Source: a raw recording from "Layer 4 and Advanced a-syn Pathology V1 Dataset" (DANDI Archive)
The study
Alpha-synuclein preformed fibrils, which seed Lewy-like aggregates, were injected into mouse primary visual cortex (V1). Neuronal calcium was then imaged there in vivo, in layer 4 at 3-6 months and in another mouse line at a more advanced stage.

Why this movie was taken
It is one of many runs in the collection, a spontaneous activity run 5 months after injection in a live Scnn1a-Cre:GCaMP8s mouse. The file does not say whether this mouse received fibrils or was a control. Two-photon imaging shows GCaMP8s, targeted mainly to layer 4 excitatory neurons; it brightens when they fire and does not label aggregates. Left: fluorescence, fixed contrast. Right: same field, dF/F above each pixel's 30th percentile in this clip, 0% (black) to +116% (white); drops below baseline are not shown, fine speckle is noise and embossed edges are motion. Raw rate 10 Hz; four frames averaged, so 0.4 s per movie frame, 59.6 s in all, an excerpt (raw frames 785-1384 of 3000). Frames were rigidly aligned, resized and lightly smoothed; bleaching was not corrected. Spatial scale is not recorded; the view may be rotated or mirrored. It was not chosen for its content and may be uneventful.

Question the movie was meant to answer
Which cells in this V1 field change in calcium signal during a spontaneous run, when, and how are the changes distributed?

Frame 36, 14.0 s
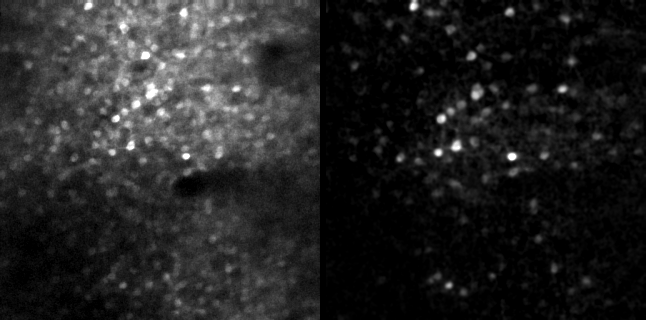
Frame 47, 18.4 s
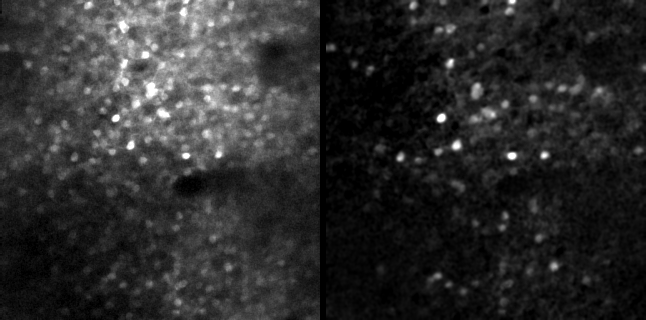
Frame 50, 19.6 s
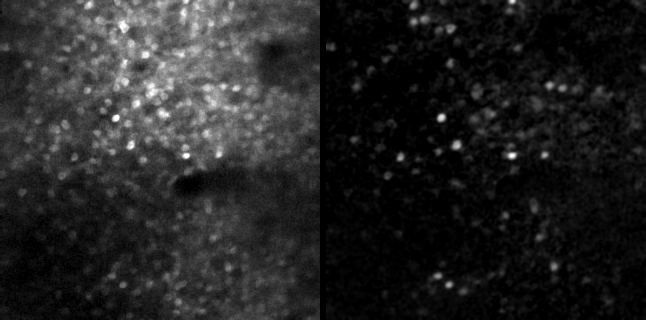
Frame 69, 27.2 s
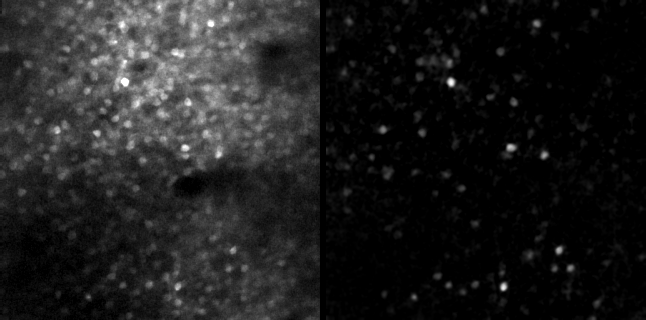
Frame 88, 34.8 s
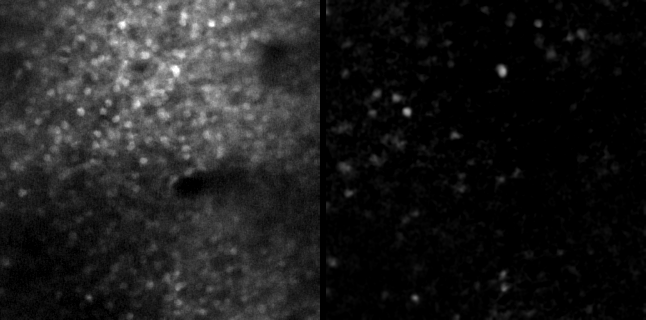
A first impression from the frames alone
A second recurring set: cells of about 11-20 s appear to return together at about 44-49 s. The notes treat the 44 s volley as a new set. On the contact sheets, its two adjacent somata lie where the lower row cells were at 13.6-15.2 s. The lower soma, the gap-edge neuron and part of the flank line also reappear in matching positions. Some of the diagonal row is also raised at 0-1.6 s. With the set at 35-38 and 49-55 s, this gives two partly distinct groups that each return. At 49.2 s the lower soma and gap-edge neuron (first set) are raised together with the high cluster soma (second set), so a simple switch between two focal depths does not easily explain everything. Recurrence from shared recurrent or thalamic input is inference. Cell identity is judged by eye, and slow plane movement could still reveal the same cells.

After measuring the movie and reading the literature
A few V1 cells brighten twice; most do not
Eleven of 39 strongly active neurons in a mouse's visual cortex (three of them confirmed to within a pixel) brightened at 11-21 s and again at 44-49 s, but cells that were quiet the first time brightened just as often in the second period, so the return of a group is not shown, and movement in depth was not ruled out.

Three tests the claim needs could not be run or came out against it. No z-stack or structural channel exists to measure depth; the full 3000 frames are not available, so there is one pair of episodes; and the group test was negative.

What is seen. Three somata (left of the adjacent pair, lower soma, gap-edge neuron) brighten at the same place, to within 1 px, at 11-21 s and at 44-49 s, with peaks of 0.6-1.1 dF/F. The right adjacent soma is about 2 px off. Three other bright first-episode cells, including the end of the diagonal row, do not return or barely do. The lower soma and gap neuron also fire at 39.6 and 42.4 s, and the order of starting differs between episodes.

What happens to the group. Of 39 strongly active first-episode cells, 11 regain half their peak at 44-49 s. But at a fixed level 36% of them (14 of 39) are raised, and so are 36% of cells that were quiet before (54 of 149). Whole-episode onset sets share 25 cells where chance gives 21. One volley does better: 17 of 27 cells starting at 44 s had started at 10-15 s, against 8.5 in a local shuffle. That window was picked after the fact; scanning all times gives family-wise p 0.13, and 0.005-0.42 as bins move. Among the 99 cells with a clear soma between episodes the excess is not significant (7 of 11 against 4.7), and it lies mainly in cells not clearly visible then. A repeat of 30% would usually be missed.

The other set returns better: 9 of 10 cells strong at 34-39 s are back at 49-55 s, none at 11-17 s, and it gives this movie's best window pair (p 0.007). Six of the 10 are already up at 44-49 s, so the sets are not cleanly separate.

Movement in depth stays open. Texture away from cells tracks the cells at r 0.94, changes most at 10.6 s, and nearly fully predicts the lower soma's first peak (1.08 of 1.09), though only 0.21-0.50 of the named second peaks. It includes activity, so it cannot decide. Rises far outnumber drops over the clip (9.9% to 0.7% of pixels), which favours activity, but over 1.2 s at the two volleys rises and falls are nearly equal.

Other movies: one of five passes the onset test, and it contains an abrupt block change; none clearly passes the window test.

Partly rotating V1 groups are known in layer 2/3 (PMC8376248). Cause, input and any link to fibrils are untested.

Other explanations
1. Axial tissue movement makes or enlarges the apparent return (about 0.25 as main cause; not excluded as contributor). FOR: texture >8 px from any ROI follows the ROI similarity pattern at r 0.94 (0.66-0.89 in the other five), +0.09 for the 44 s volley vs 11-21 s and -0.26 for set 2; texture change is largest at 10.6 s (1.24x median) and raised at 43.0-44.2 s (about 1.15x); alignment shifts reach 4 px at 12.8 s; the overlap excess lies in ROIs without a clear soma between episodes (6 of 16 vs 2.7, p 0.029; 10 of 16 vs 3.8, p 0.001) and is not significant in the visible ones; texture components predict 1.08 of the lower soma's 1.09 first peak and 0.67 of the gap neuron's 1.04. AGAINST: they predict only 0.21-0.50 of the four named second peaks of 0.60-1.02; rise/drop asymmetry over the clip; the three matched somata are visible throughout. This texture also contains dim cells and neuropil activity, so it is not a clean depth measure.
2. A real ensemble with partly repeated membership (about 0.12). FOR: the 44 s volley. AGAINST: all counts above; scanning all pairs gives family-wise p 0.13, and 0.005-0.42 by bin phase with a different top pair each time. Planted repeats of 50% are found 100 of 100 times, 40% 55, 30% 8, so a small repeat would be missed; the 99 visible ROIs have lower power still.
3. Eye-matched different cells: rejected for three somata, open for the right adjacent soma (2 px), moot for the row end and cluster, which do not return.
4. Processing. Rigid alignment cannot correct depth; the 30th-percentile baseline hides drops; four-frame averaging and smoothing blur onset order below about 0.8 s and mix close neighbours; the 60 s excerpt holds only one pair of episodes. None would by itself create three matching somata (seen in the left panel, with local ring subtraction), but they could hide or inflate group overlap.

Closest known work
PMC8376248 (opened, passages), nearest: V1 layer 2/3 ensembles in awake mice, spontaneous and evoked, with circular-shift surrogates; some ensembles stable, others transient, only a small proportion of neurons repeatedly active. Same: partial, rotating membership. Differs: layer 2/3, 5-min sessions, multiplane, no fibrils. What is left as new here is only an unreplicated layer 4 example.
PMC8643497 (opened, passages): striatal fibril seeding; higher S1 layer 2/3 activity and whisking-associated correlation, no difference in correlation in stationary epochs. Differs: region, layer; no recurrence test in the passages read.
PMC7318612 (opened, passages): z-motion in V1 during locomotion alters fluorescence and needs an activity-independent marker; somata said to be less affected than boutons.
PMC9197391 (search opening only): ensemble formation in slices.

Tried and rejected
First registration call failed on a library argument, redone. Per-cell circular shifts gave very small p for several pairs, but ignore shared slow structure, so are not used as proof. Active-set overlap depends on window: 20 vs 11.7 (p 0.002) for early windows, 33 vs 39.6 (below chance) for whole ones. Up/down onset asymmetry is not robust to step length. The onset test did not detect recurrence in the grating runs, where repeats are visible in the ROI matrices, so it is insensitive with few cells. Field matching to the mouse's other runs failed. Not runnable: z-stack depth covariate, structural channel, behaviour, and the full 3000 raw frames.

